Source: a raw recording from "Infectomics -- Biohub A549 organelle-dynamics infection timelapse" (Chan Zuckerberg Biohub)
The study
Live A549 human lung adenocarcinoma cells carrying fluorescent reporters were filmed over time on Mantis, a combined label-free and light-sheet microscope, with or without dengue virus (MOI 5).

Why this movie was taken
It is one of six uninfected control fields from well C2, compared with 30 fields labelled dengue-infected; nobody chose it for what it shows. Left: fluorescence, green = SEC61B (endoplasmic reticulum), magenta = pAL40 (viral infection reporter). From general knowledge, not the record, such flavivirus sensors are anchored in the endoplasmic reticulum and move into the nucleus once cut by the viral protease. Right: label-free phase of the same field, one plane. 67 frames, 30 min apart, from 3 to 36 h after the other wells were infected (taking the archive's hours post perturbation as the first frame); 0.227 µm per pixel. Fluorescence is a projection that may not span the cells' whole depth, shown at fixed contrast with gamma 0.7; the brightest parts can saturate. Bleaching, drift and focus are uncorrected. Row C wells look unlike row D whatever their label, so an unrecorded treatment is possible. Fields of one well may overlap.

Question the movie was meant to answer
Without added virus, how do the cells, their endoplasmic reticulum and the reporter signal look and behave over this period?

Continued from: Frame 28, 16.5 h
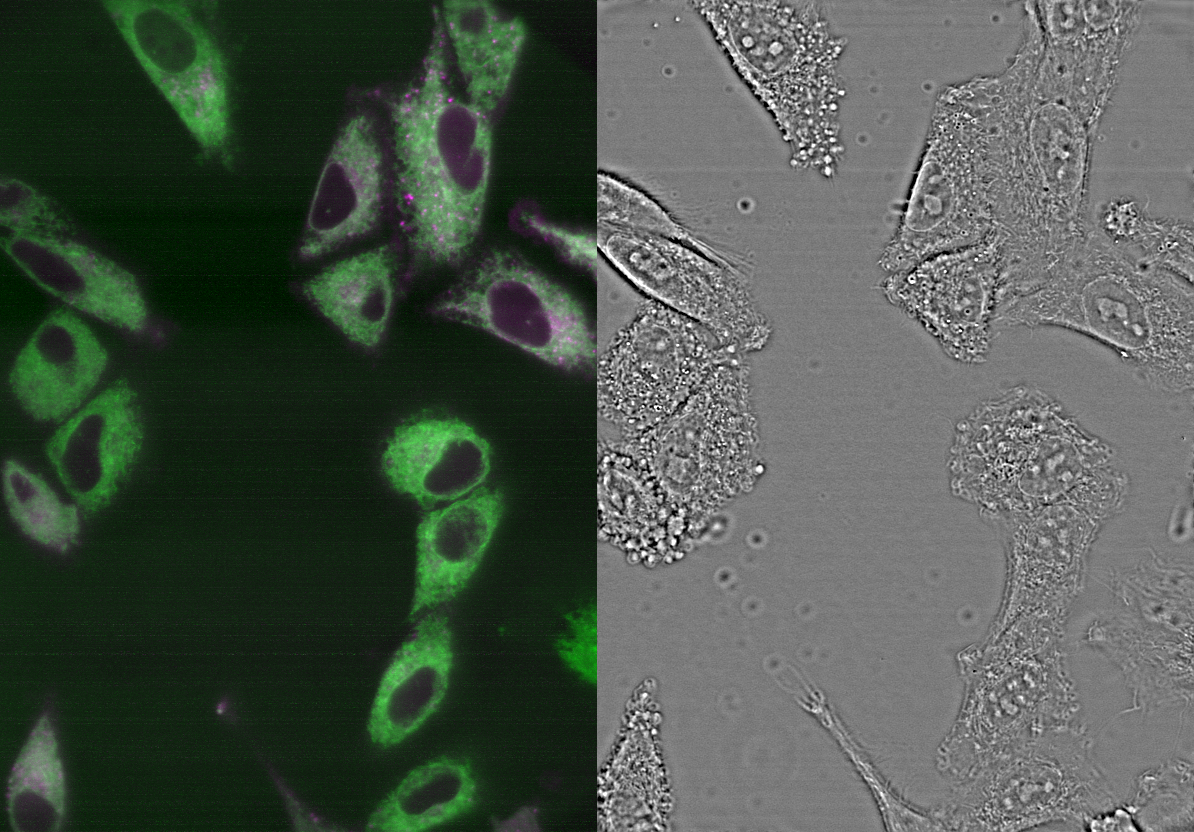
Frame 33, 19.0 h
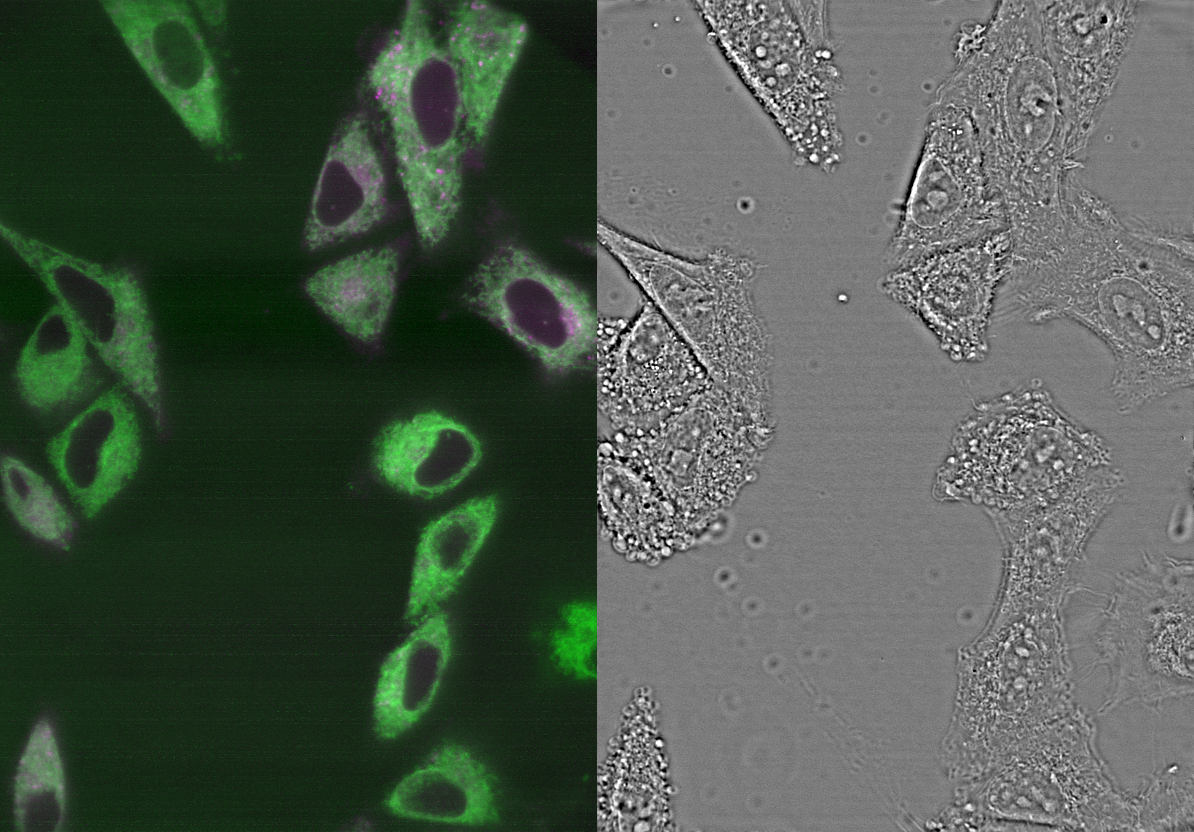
The cell from the left edge is squeezing around its neighbours, probably because their bodies steer its migration. It has wrapped along their free margin as a thin sheet in phase, with its nucleus following, reticulum filling the front and a thin SEC61B-marked tail trailing. Its pAL40-marked ruffle has faded to a small tip.

The central cell's lower daughter is losing its clear SEC61B opening, now only a faint dip, with pAL40 over the same area, yet phase still shows an oval nucleus without mitotic rounding. Reticulum covering the nucleus, or the nucleus sitting outside the imaged depth, is likelier than envelope breakdown or sensor entry.

The bottom cell held its long process until 17.5 h, then withdrew it within 30 minutes, leaving fine fibres; adhesion release under tension would explain the delay and speed. A right-edge cell withdrew by 17.5 h, leaving radiating fibres, and returned by 18.5 h, perhaps after dividing out of view. No visible nucleus shows clear sensor accumulation.

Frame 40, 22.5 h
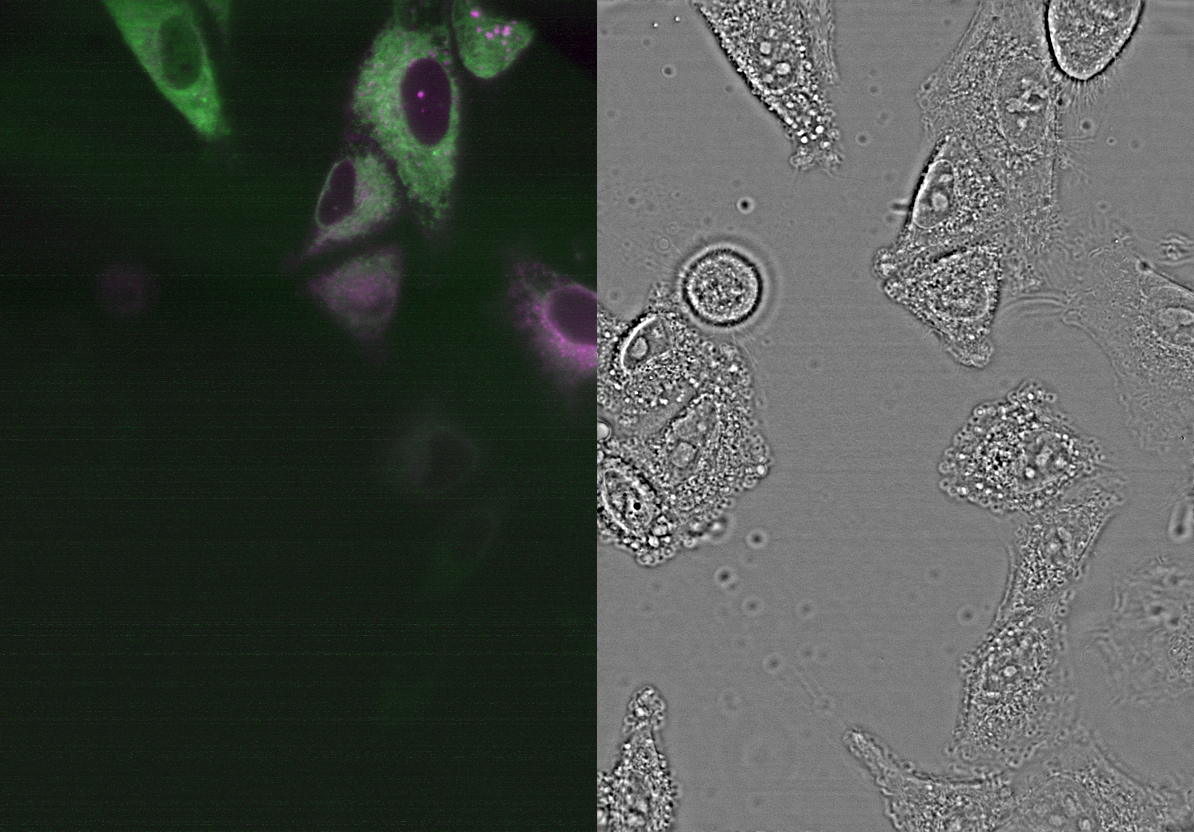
The wrapping cell in the left group has given up its migrating shape and become a sphere, probably by entering mitosis, although loss of adhesion or early death is possible. It was still a spread sheet at 21.0 h. By 21.5 h it was round and refractile, with SEC61B filling a dim disc that had no clear nuclear opening. It is still round at 22.5 h with no furrow or clear chromosome plate, whereas earlier divisions here took about 30 minutes from rounding. If mitotic, it is therefore delayed or arrested. The top-right cell has also rounded, between 22.0 and 22.5 h, but keeps retraction fibres and a cluster of pAL40 puncta, so mitotic entry is more likely there.

The lower cells have not lost their reticulum: their fluorescence drops abruptly while phase shows them intact, so this is uneven light-sheet illumination or focus. Relative pAL40 gains at 22.5 h are thus unreliable. One upper nucleus shows pAL40 puncta, probably overlying vesicles, without diffuse filling. A bottom cell has extended a new process.

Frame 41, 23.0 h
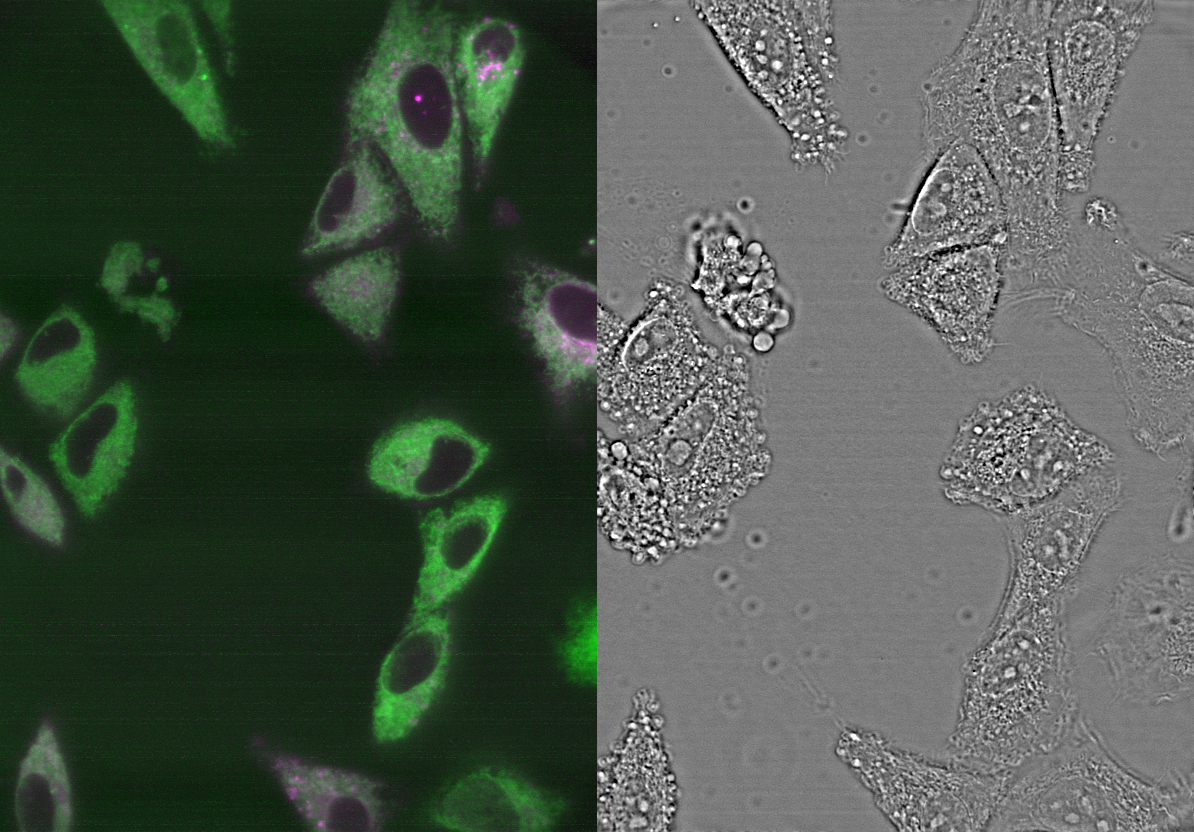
The rounded cell beside the left group has broken its long arrest. Within 30 minutes its smooth sphere has become an elongated, irregular body crowded with phase-bright blebs, and SEC61B now lies in two main masses with small lobes between them and no recognisable nucleus. Two masses suggest a violent exit from mitosis with cleavage under way, the blebs coming from strong cortical contraction. Apoptosis with reticulum fragmentation would look similar at this moment, and no chromosomes were resolved, so its fate is open. Its neighbours stay spread, so the disturbance is confined to one cell.

The top-right cell has respread as a tapered cell with a SEC61B-rimmed nucleus and pAL40 puncta beside it. The timing fits completed mitosis, but furrowing was not filmed and a sister is not clearly visible.

Fluorescence has returned in the lower cells, showing intact reticulum and dim nuclei, which confirms that their earlier loss was optical. One pAL40 punctum persists over the upper nucleus, without diffuse sensor accumulation.

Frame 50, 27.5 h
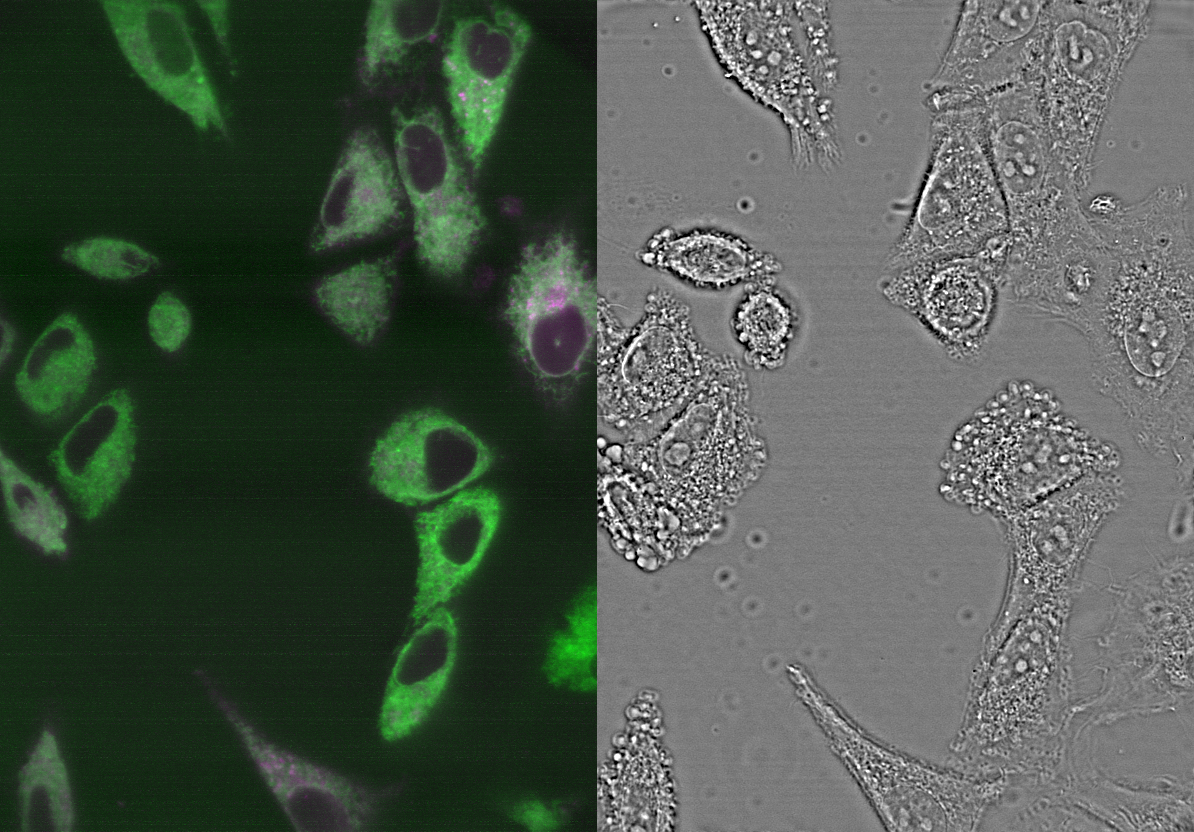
The rounded cell beside the left group has divided, so its blebbing at 23.0 h was violent mitotic exit rather than death. By 23.5 h it had become two compact bodies, about 2 h after rounding, and both keep continuous SEC61B, which argues against apoptotic fragments. One has elongated slowly around a small clear nucleus. The other showed a small opening only briefly, around 24–25 h, and is still round and refractile at 27.5 h, whereas earlier daughters flattened within 30 minutes. The delayed mitosis may have left weak adhesion or chromosome errors, neither resolved here.

The large upper cell has also divided. It rounded between 24.0 and 24.5 h, with SEC61B layered around an irregular centre, and two daughters were present by 25.0 h. The lower daughter's nucleus went from several lobes to a folded, then oval form, as if the reassembled envelope were expanding and smoothing. The pAL40 punctum over the parent nucleus did not reappear.

In the right-edge cell, the nucleus has moved to the other side of the pAL40 cluster. No nucleus shows clear sensor accumulation.

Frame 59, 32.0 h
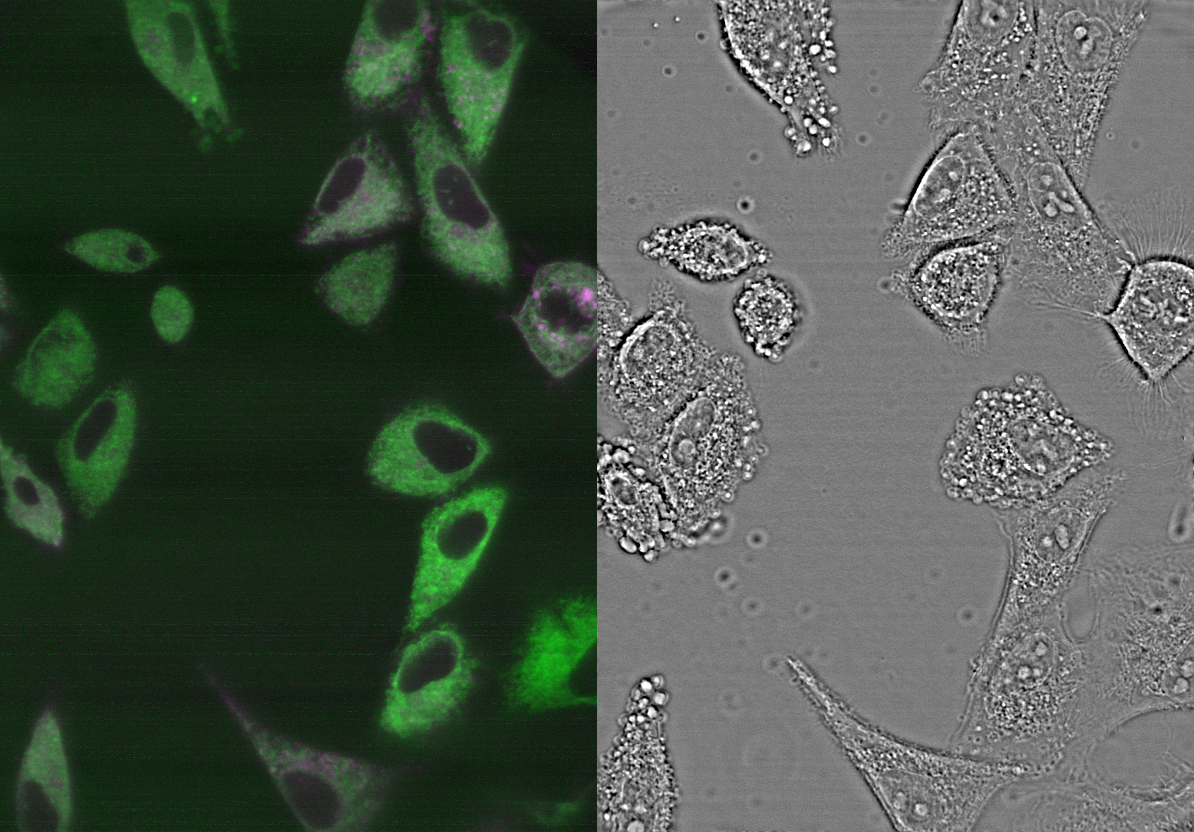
The right-edge cell has entered mitosis, rounding up between 31.5 and 32.0 h. It can be followed back to the left daughter born at 6.0–6.5 h, so one full cycle took about 26 h. Retraction fibres now radiate from it, and SEC61B has lost its nuclear rim and layers around an irregular dark centre, probably chromosomes and spindle. Beforehand its nucleus folded deeply at 30.0 h, and the pAL40 cluster lay partly over it, making it look hazier at 31.0 h. That was not sensor activation: puncta are now scattered around the centre, which holds about half the former nucleus's pAL40, again suggesting that soluble reporter disperses at envelope breakdown and is excluded by chromatin.

In the elongated cell beside it, SEC61B strands have crossed the nucleus since about 27 h without rounding, so envelope folds alone do not announce division.

The compact daughter of the delayed division is still round over 8 h later, so it has failed to respread, though its reticulum persists. The upper-left cell still alternates between trailing fibres and phase-bright blebs at its tip, as a cortex repeatedly contracting and readhering would. No interphase nucleus shows clear sensor accumulation.

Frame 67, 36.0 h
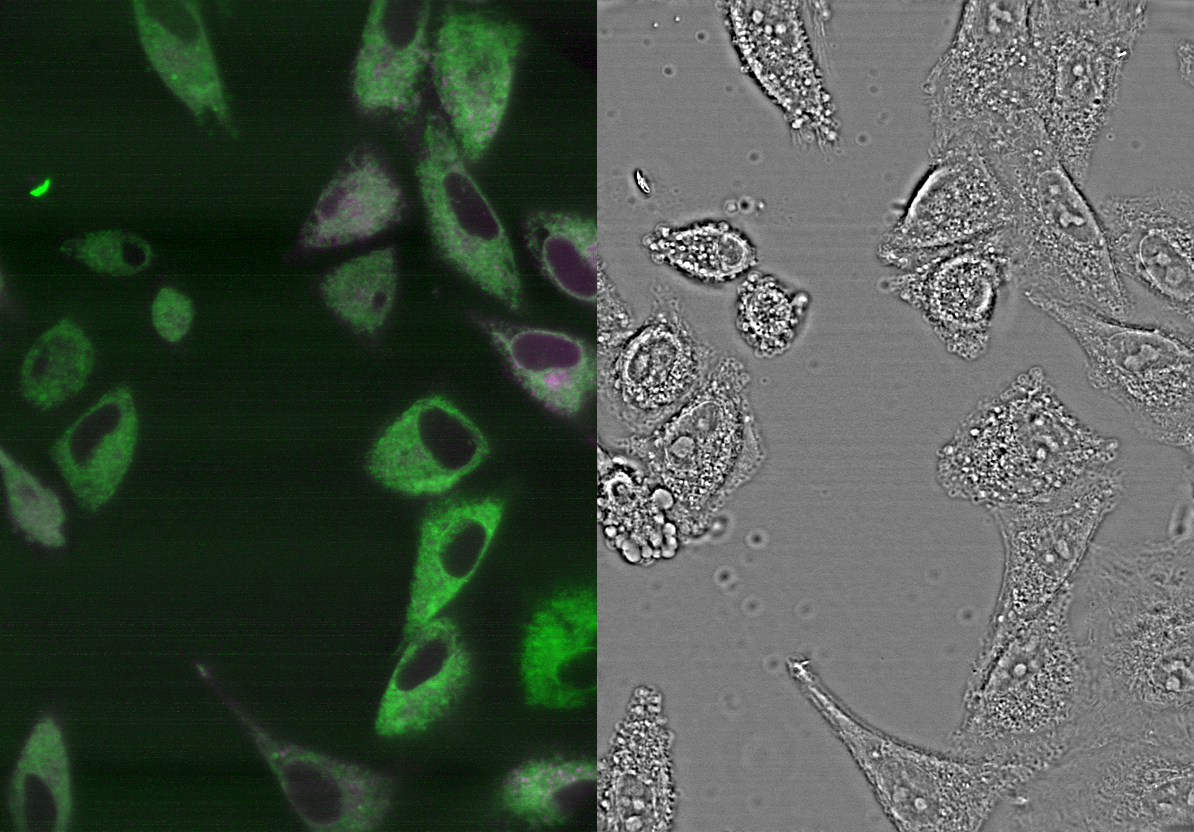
The right-edge cell has divided, and its daughters hold more nuclear pAL40 than their neighbours, though no more than expected for this lineage. Two small bodies had separated by 32.5 h; by 33.5 h both daughters had spread, with large nuclei rimmed by SEC61B. An even haze fills both nuclei through 36.0 h, roughly three times that of most neighbours, but only slightly above their mother's nucleus at 31.5 h, about half the perinuclear level, and below what most nuclei held at 3.0 h. High expression, with soluble reporter re-entering after envelope reassembly, explains this better than sensor cleavage. pAL40 puncta lay toward the sister just after cleavage but on the far side by 33.0 h, so that position is reached after division.

Daughters born between 5 and 7.5 h and still in view have not divided again, so cycle lengths vary. The elongated neighbour lost its nuclear strands without dividing. The compact daughter is still round over 12 h after the delayed division. The lower-left blebbing cell, which has blebbed since 11.5 h, again hides its SEC61B opening, as it has on and off; its reticulum stays continuous, so chronic contraction is likelier than death. The central cell's lower daughter shows a small opening again, so its nucleus was probably only covered.

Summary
Uninfected A549 cells keep moving and dividing, and their endoplasmic reticulum is remodelled along with them. In interphase, SEC61B rims the nucleus, packs beside it and opens into a network that follows protrusions but often stops short of ruffles. Cell outline and reticulum extent can change separately, as at the lower pair's waist. At mitosis the nuclear rim disappears, reticulum layers around the chromosome region, and daughters rebuild rimmed nuclei. Eight cells divided in view, near 4–5, 6–6.5, 7–7.5, 12–13, 15–15.5, 21.5–23.5, 24.5–25 and 32–32.5 h. Three more probably divided at or beyond the field's edge, at 10.5–11.5, 14.5–15.5 and 22.5–23 h. Most finished within about an hour of rounding. One took about 2 h, and one of its daughters stayed compact to 36 h. One daughter born at 6.0–6.5 h divided again after about 26 h, while several of the same age did not divide by 36 h. Envelope folds and lobes came and went. Blebbing reversed in one left-group cell, but it became long-lasting in several others, including daughters that respread poorly after mitosis, and bright surface detail in phase grew through the movie.

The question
The movie answers it partly. Without added virus the reticulum stays continuous through migration and division (3.0, 10.5, 19.0, 36.0 h), is reorganised at mitosis (6.0, 32.0 h), and no cell in view clearly died, though chronic blebbing means not all look healthy. pAL40 stays mainly extranuclear, in reticulum-like signal, puncta and ruffles. Nuclear haze is not zero: background-corrected, it sits at about 0.4–0.6 of the perinuclear level in most nuclei and falls in absolute terms from 3 to 36 h. A dengue-labelled field from well D4 looks quite different, with some nuclei reaching two to five times the surrounding signal by 14.5 h. A similar ER-anchored reporter also showed no nuclear translocation in uninfected cells (PMC9640912). A dengue-labelled field from well C3 showed no such filling either, so row C is doubtful as a comparison. Dropout at 22.5 h, limited depth and uncorrected bleaching limit slow trends, and one field cannot define normal behaviour.

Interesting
First, nuclear pAL40 differs between cells and follows lineage: the right-edge daughters (33.5–36.0 h) match their mother. The chromosome region held less pAL40 than the preceding nucleus at 4.5 and 32.0 h, about half, and slightly less at 6.0 h. Some reporter may be soluble, released at envelope breakdown and re-entering later. Confidence is moderate for the pattern, low for the cause. A chromatin marker and an uncleavable sensor would test it.

Second, the slow mitosis was followed by a daughter that failed to respread for over 12 h, and blebbing persisted from 11.5 and 13.0 h in other new daughters. Chromosome errors, weak adhesion, light exposure or an unrecorded row C treatment could explain this. Confidence in the sequence is fairly high, low in the cause. Labelled histone, a caspase reporter, adhesion markers and unexposed fields imaged only at the end would test it.

Third, pAL40 puncta look plentiful early and sparse by 36 h, but this is largely dimming: median cell signal falls by about 60% for pAL40 and 50% for SEC61B, and puncta counted relative to their own cell's brightness change little. Bleaching, lower expression or vesicle turnover remain possible, so confidence in a biological loss is low. Unexposed fields imaged only at the end, with lysosome and Golgi markers, would separate these.

